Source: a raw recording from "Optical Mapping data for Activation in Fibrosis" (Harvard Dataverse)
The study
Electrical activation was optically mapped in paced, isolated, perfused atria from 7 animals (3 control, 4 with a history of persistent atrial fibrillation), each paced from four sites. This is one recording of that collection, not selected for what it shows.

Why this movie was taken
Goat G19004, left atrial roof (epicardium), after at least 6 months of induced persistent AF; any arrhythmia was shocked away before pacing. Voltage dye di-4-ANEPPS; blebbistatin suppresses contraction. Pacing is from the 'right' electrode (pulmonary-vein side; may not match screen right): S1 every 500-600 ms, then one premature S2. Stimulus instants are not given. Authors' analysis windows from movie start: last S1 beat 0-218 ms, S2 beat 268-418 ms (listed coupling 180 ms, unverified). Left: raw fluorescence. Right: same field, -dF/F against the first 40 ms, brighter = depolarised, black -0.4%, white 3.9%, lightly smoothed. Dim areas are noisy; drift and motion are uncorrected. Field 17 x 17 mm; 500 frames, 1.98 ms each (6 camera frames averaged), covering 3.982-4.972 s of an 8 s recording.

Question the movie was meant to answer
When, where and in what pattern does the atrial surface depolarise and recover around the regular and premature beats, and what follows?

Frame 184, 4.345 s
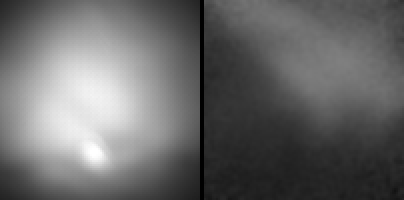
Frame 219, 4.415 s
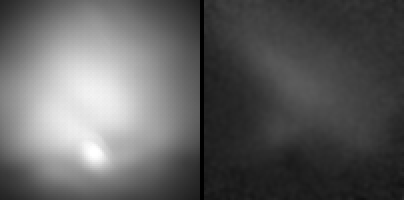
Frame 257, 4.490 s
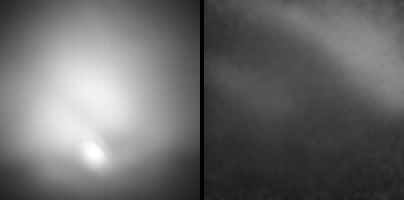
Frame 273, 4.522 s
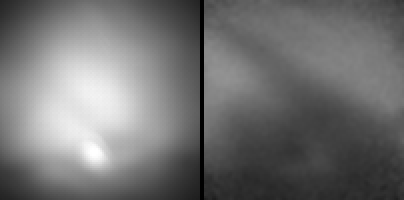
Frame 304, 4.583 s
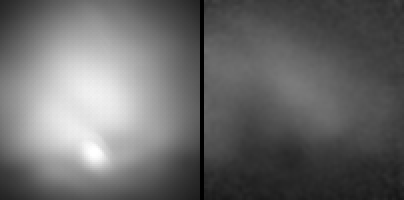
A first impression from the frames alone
Breakthrough-to-next-entry gap shrinks, which argues against the line being an obligatory limb of re-entry. Seen: from the note times, breakthrough precedes the next clear entry by about 80 ms (S2, 4.345 to 4.426 s), about 66 ms (third wave, 4.541 to 4.607 s), about 45 ms (fourth, 4.736 to about 4.78 s) and only about 15 ms (fifth, 4.897-4.910 to 4.91-4.926 s). Over the same waves, entry intervals fall only from about 190 to 160 ms. Inference: if each wave had to cross this line and return to the corner, the return time should stay similar or lengthen as conduction fails. It collapses instead, so the roof beyond the line looks more like a passively driven bystander. The source, whether focal, paced or re-entrant elsewhere, keeps its own timing. A return path starting from an earlier, deeper crossing cannot be excluded. The notes leave re-entry open but do not make this test.

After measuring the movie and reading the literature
Far-side breakthroughs do not time the next entry
In one goat atrium that began firing fast after an early stimulus, the time from activation beyond a slow line to the next incoming wave varied from tens of milliseconds to almost none over four waves, so a simple surface return from that area is unlikely to start each wave, although a hidden or longer return could not be tested.

After one premature beat, this atrium with a history of persistent AF keeps firing. In 5 of 5 later entries (S2 included) the wave comes from the upper right and slows at an oblique line; tissue beyond activates late. Does that far tissue carry the limb that triggers the next wave? The decisive tests (resetting over more cycles, the other surface, the stimulus log) cannot be run here.

Much of the timing holds. Entries peak at 265, 455, 634, 796 and 940 ms; the first central or right activation beyond the line is at 360, 554-566, 744 and 913 ms. Gaps to the next entry are 95, 80, 52, 27 ms. But the gap is interval minus delay: of 68 ms lost, 46 is shortening of the entry interval. Only 1 of 4 ways of measuring gives steady shrinkage; in all four the last two gaps are much shorter than the first two. Measured by onsets, they are 82, 51, 4, 12 ms.

The reader missed a left-side activation in wave 3 at 499-507 ms, just as the front reaches the line (505 ms). It cannot have crossed slowly along the surface. Wave 4 starts as an isolated lower-right spot. 'Driven across the line' is too simple.

Evidence for the reader's conclusion: no fixed lag fits 4 pairs; in 2 of 4 the edge fires almost with the breakthrough; in the one wave traced, no upstroke lies between far patch and corner; and after the one near-failure (3-5% of far pixels, null windows 0%), the next entry came on the shortest interval.

Evidence against: far-side extent does not fall steadily (wave 4 reaches 89%); wave 5 was also the weakest at entry, and at a low threshold reaches 22%; wave 4 could feed the 940 entry by a longer path; a 135 ms lag recurs in 2 of 4 pairs. Averaging and smoothing blur by a few ms, far less than the changes, but optical depth averaging can hide deep waves.

Of five other movies two have rapid runs: G19003 is compatible, control G19008 shows no shrinkage and the opposite slope; three are quiet.

The source paper (PMC8496790) analyses only S1 and S2. Breakthroughs and the driver-versus-bystander question are familiar. Left as new is the timing in this one run. A direct, fixed surface return is unlikely; that the far region is a bystander is plausible and unproven.

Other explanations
1. Re-entry through a deep, lateral or beat-skipping return not seen on this surface (25%). For: the left-side wave (499-507) precedes the 634 entry by about 135 ms, as a weak far-side hump at ~320 precedes 455; wave 4 is widespread before 940. Against: the 135 ms lag occurs in 2 of 4 pairs only; the hump exceeds dF/dt 1.0 in 0.1% of pixels; skip-one lags are 272, 232, 162 ms. Not excluded.
2. Shifting multiple waves or sources, so no fixed driver and no bystander (17%). For: wave 3 partly from the left, wave 4 from an isolated lower-right spot (744), right edge 752 but band 796. Against: an upper-right entry in 5 of 5 post-S1 waves.
3. Obligatory surface re-entry with fixed return (2%). Against: tests (1)-(3).
4. Further paced stimuli (1%). The protocol gives one S2; log unavailable, so not tested.
5. Artefact as the timing trend: unlikely. The weak wave-5 patch (1.1-1.4) is the most exposed, but null windows give 0.0% above 1.0.

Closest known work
Nearest: PMC8496790 (opened), same dataset: slow regions expand and a block line can form on S2 in AF goats. Left as new: only the timing of the post-S2 waves in this one recording.
PMC6072874 (opened at passages): goat AF, left atrial free wall; variable waves, frequent breakthroughs, short-lived re-entry, driver-versus-bystander question; differs, established AF, electrodes, no onset or lag test.
PMC7047215 (opened at passages): model and human mapping of breakthroughs with endo-epicardial dissociation; a likely explanation for isolated far-side spots; no return timing.
PMC8007783 (opened at passages): model of passive fibrillatory conduction, self-sustaining activity and resetting; same question, simulation.
PMC11802512, PMC13678072 (abstracts only): breakthroughs common, full circuits rare.
PMC4729779 (Angel 2015): cited by the source, not readable.

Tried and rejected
Could not be run: phase resetting over the remaining 3 s, opposite-surface mapping, stimulus log.
My own first claims narrowed by a check: that far-side extent falls progressively (wave 4 reaches 89%), and that the left-side wave is the largest of wave 3 (reverses with median subtraction). The earlier 71% for wave 4 was a sub-window.
Constant lag with five breakthrough definitions: SD 30-50 ms. Right spot as wave-5 breakthrough: it fires at 962, after the 940 entry (gap -22). Constant-lag deep crossing: 2 of 4 pairs. Skip-one lag: not constant.
Processing: movie is an average of 6 camera frames (1.98 ms) with 1.4 ms and 1-pixel smoothing, plus my smoothing; this can blur onsets by a few ms, so gaps of 4 and 12 ms mean 'nearly simultaneous', but cannot produce changes of 50-70 ms. Light scatter and depth averaging can merge layers and hide deep waves. The 1 s excerpt limits the count to 4 and could select a transient. Fixed contrast, no drift correction and field-wide shifts (near 500, 602, 750 ms) affect extent, mainly in wave 3.

